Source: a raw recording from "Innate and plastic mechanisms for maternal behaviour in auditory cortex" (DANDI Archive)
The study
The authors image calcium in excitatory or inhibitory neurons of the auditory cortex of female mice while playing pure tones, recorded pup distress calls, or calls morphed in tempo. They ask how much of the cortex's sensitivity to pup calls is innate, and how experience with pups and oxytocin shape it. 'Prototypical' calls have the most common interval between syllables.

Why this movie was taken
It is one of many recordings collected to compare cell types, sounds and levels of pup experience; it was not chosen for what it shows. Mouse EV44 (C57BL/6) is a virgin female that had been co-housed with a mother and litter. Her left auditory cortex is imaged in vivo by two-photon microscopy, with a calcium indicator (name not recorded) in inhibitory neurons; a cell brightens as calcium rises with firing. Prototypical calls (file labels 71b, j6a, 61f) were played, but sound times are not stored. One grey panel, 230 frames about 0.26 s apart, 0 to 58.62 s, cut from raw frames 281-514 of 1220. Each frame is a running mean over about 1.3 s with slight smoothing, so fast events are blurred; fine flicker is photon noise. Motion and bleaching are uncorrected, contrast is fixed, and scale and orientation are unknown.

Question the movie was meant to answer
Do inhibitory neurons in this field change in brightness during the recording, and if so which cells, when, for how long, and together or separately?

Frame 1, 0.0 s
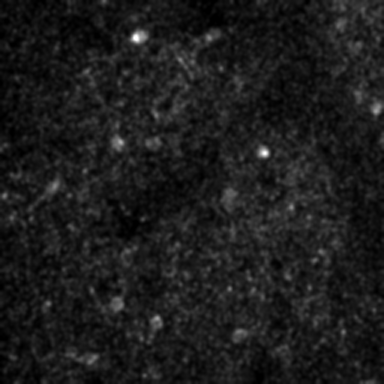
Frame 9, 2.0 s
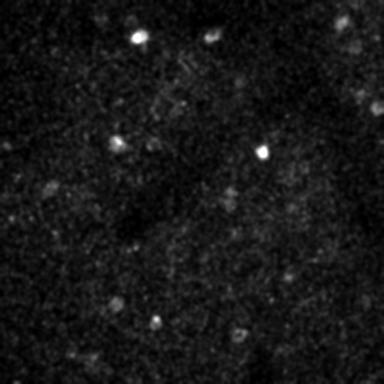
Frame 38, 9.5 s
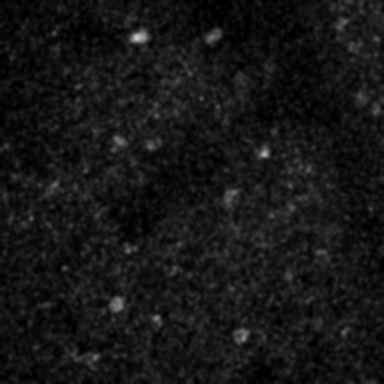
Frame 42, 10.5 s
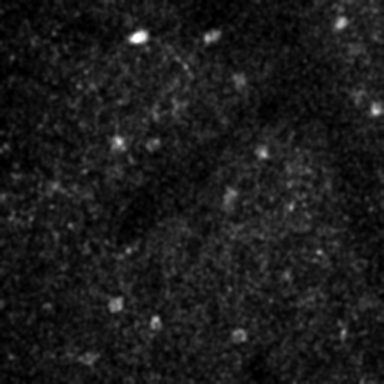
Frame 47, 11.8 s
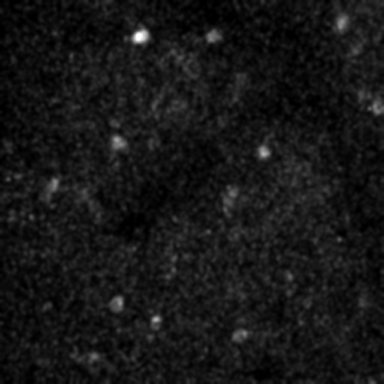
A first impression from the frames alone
Response strength may follow a three-trial pattern, as expected if three calls rotate. The central cell makes a steep late rise after the peaks near 0.4, 21.0, 31.2 and 51.5 s. It does not join near 10.5 s and only recovers weakly after 41.2 s. Those two weak trials are three cycles apart, and three call files (71b, j6a, 61f) were played. The small lower soma is also weak near 41 s and only moderate near 10.5 s. A fixed rotation would make this stimulus selectivity in one interneuron. Play order is unknown and six trials can match by chance; other cells, such as the left-of-centre cell, do not clearly follow the pattern.

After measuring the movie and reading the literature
Every third sound may evoke a weaker response
One inhibitory nerve cell in a mouse's hearing cortex responds weakly to the second and fifth of six sounds, but the surrounding tissue dips on the same trials, and at the matching positions of a second recording, which hints that one of three rotating pup calls drives this patch of cortex less rather than that this cell is choosy.

The tests that would settle this, all thirty cycles and the stimulus log, are not available. What follows rests on six sounds, two per supposed call.

The central compact inhibitory neuron does what the first reader describes. The field brightens every 40 frames (10.2 s), probably at each sound, and the cell then rises more slowly. Its peaks are 956, 393, 1025, 1018, 625 and 885, weakest on cycles 2 and 5. Pairing cycles 1-4, 2-5 and 3-6 is the best of 15 pairings, the most six trials can show, for a cell chosen for the pattern. Early in the rise, cycle 5 hardly differs from cycle 4. The rest of the field does not follow: 11 of 30 cells have cycles 2 and 5 lowest, against 10 by chance.

Movement does not create the result: with still frames alone the peaks are unchanged. Display clipping understates it, and the running mean is too short to produce it. Taking six cycles from about thirty could produce it by luck.

Neuropil, the diffuse signal from fine processes, is also weakest on cycles 2 and 5, in all four quadrants, and correlates with the central cell (r=0.82). Once it is regressed out, the cell stays low on cycle 2 but not cycle 5. This speaks against the reader's selectivity in one interneuron.

It leaves a field-wide difference between sounds, or arousal. A second recording of the same mouse, another field with prototypical calls, shares the 40-frame lattice. Its two weakest neuropil responses, at raw frames 445 and 564, fall where a three-call rotation predicts (1 in 15 by chance). There 17 of 30 cells agree (p=0.022); in the morph recording, a negative control, 9 of 30 do (p=0.56). A naive mouse hearing pitch-shifted calls gives neuropil peaks of 492, 330, 260, 563 and 343, consistent with period three. Against this, the joint neuropil test depends on the measure: p=0.033 for peaks, 0.056 above a local floor, 0.38 above the pre-sound level, and nothing in the late window. Two further movies show no clear cycle.

I infer that a rotation in which one call drives this mouse's cortex less is the likeliest reading (about 0.55), with chance next (0.25). Which call, and why, is untested. Cell-specific selectivity is about 0.12.

The source paper could not be opened; the record gives no order. The nearest result I opened is selectivity of rat auditory units for individual vocalisations (PMC4073926); PMC5830453 reports similar responses to different pup calls. What remains new is at most a hint of unequal drive by three prototypical calls in imaged inhibitory cells.

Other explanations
(a) Chance or selection: a period-three best pairing arises 1 in 15 per cell, the cell was chosen by eye, and the main movie's 30 cells are at chance. Against: the predicted positions were weak in a second recording. About 0.25.
(b) Arousal or movement state scaling all responses: supported by the dip shared by neuropil and two cells, and by bouts at 12-14 and 55-58 s when the central cell is low and somata mid and L85 are bright. Against: trial 5 has no bout, trial 2's weakness starts before the motion, and the same cycle class is weak in another recording. About 0.15 as the whole cause.
(c) Plane shift: ends trial 6 and adds to trial 2 after 12 s. Against: still-frame peaks are unchanged. About 0.03.
(d) Spontaneous firing: 2 of 8 prominent peaks in the main movie are off-cycle, and in the morph movie large transients at raw 382, 461 and 512 are poorly locked (p=0.06). Against: locking p=0.013 here. May add to trial differences; included in (a).

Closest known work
Nearest: PMC4073926 (opened at passages). Awake rat A1 units respond reliably and selectively to a subset of individual vocalisations. Same: call-to-call differences within one animal's auditory cortex. Different: rat, adult male calls, spikes, units not identified as inhibitory, known stimuli with 50-200 repeats. Left as new: at most a hint of unequal drive by three prototypical pup calls in a field of imaged inhibitory neurons.
PMC5830453 (opened at passages): mouse auditory cortex neurons in mothers respond similarly to different pup calls; points against strong selectivity among them.
PMC3403242 (opened in full): spike-train distances between calls change with maternal experience; putative excitatory cells.
PMC5519560 (abstract seen only): V1 neuropil visual responses are more reliable than neighbouring somatic ones.
PMC8387235 (opened at passages): played-back calls in co-housed virgins, units and photometry.
PMC4460767 (opened at passages): auditory VIP cells respond late by milliseconds, not the second or so seen here.

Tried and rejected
Pixel-block population patterns, main movie: period-three rank 6-13 of 15, no support; 15980600 rank 2-4 of 15. Thirty-cell variance explained, main movie: 0.40 against chance 0.40, rank 8/15 on peak, 3/15 on window mean. Lag-three similarity of cell peaks in four other movies: not above other lags, including 15980884 where neuropil looks period-three. Late-window neuropil: joint p=0.34. Neuropil peak minus pre-level: joint p=0.38-0.41. Joint peak test with both movies permuted gives p=0.007 but the main movie suggested the pattern, so it is not relied on. Central-cell selectivity after regressing neuropil: held on 1 of 2 weak trials. My first report gave 14 of 21 cells for 15980600; the recount is 15 of 21. One script crashed and was rerun.
Processing: the 5-frame running mean blurs about 1.3 s, much shorter than the 10.2 s cycle, so it cannot make a three-cycle pattern; it can mix motion frames into neighbours. Excerpting to 6 of about 30 cycles can readily yield a chance pattern and is the main weakness. It is a single imaged plane, with no projection.

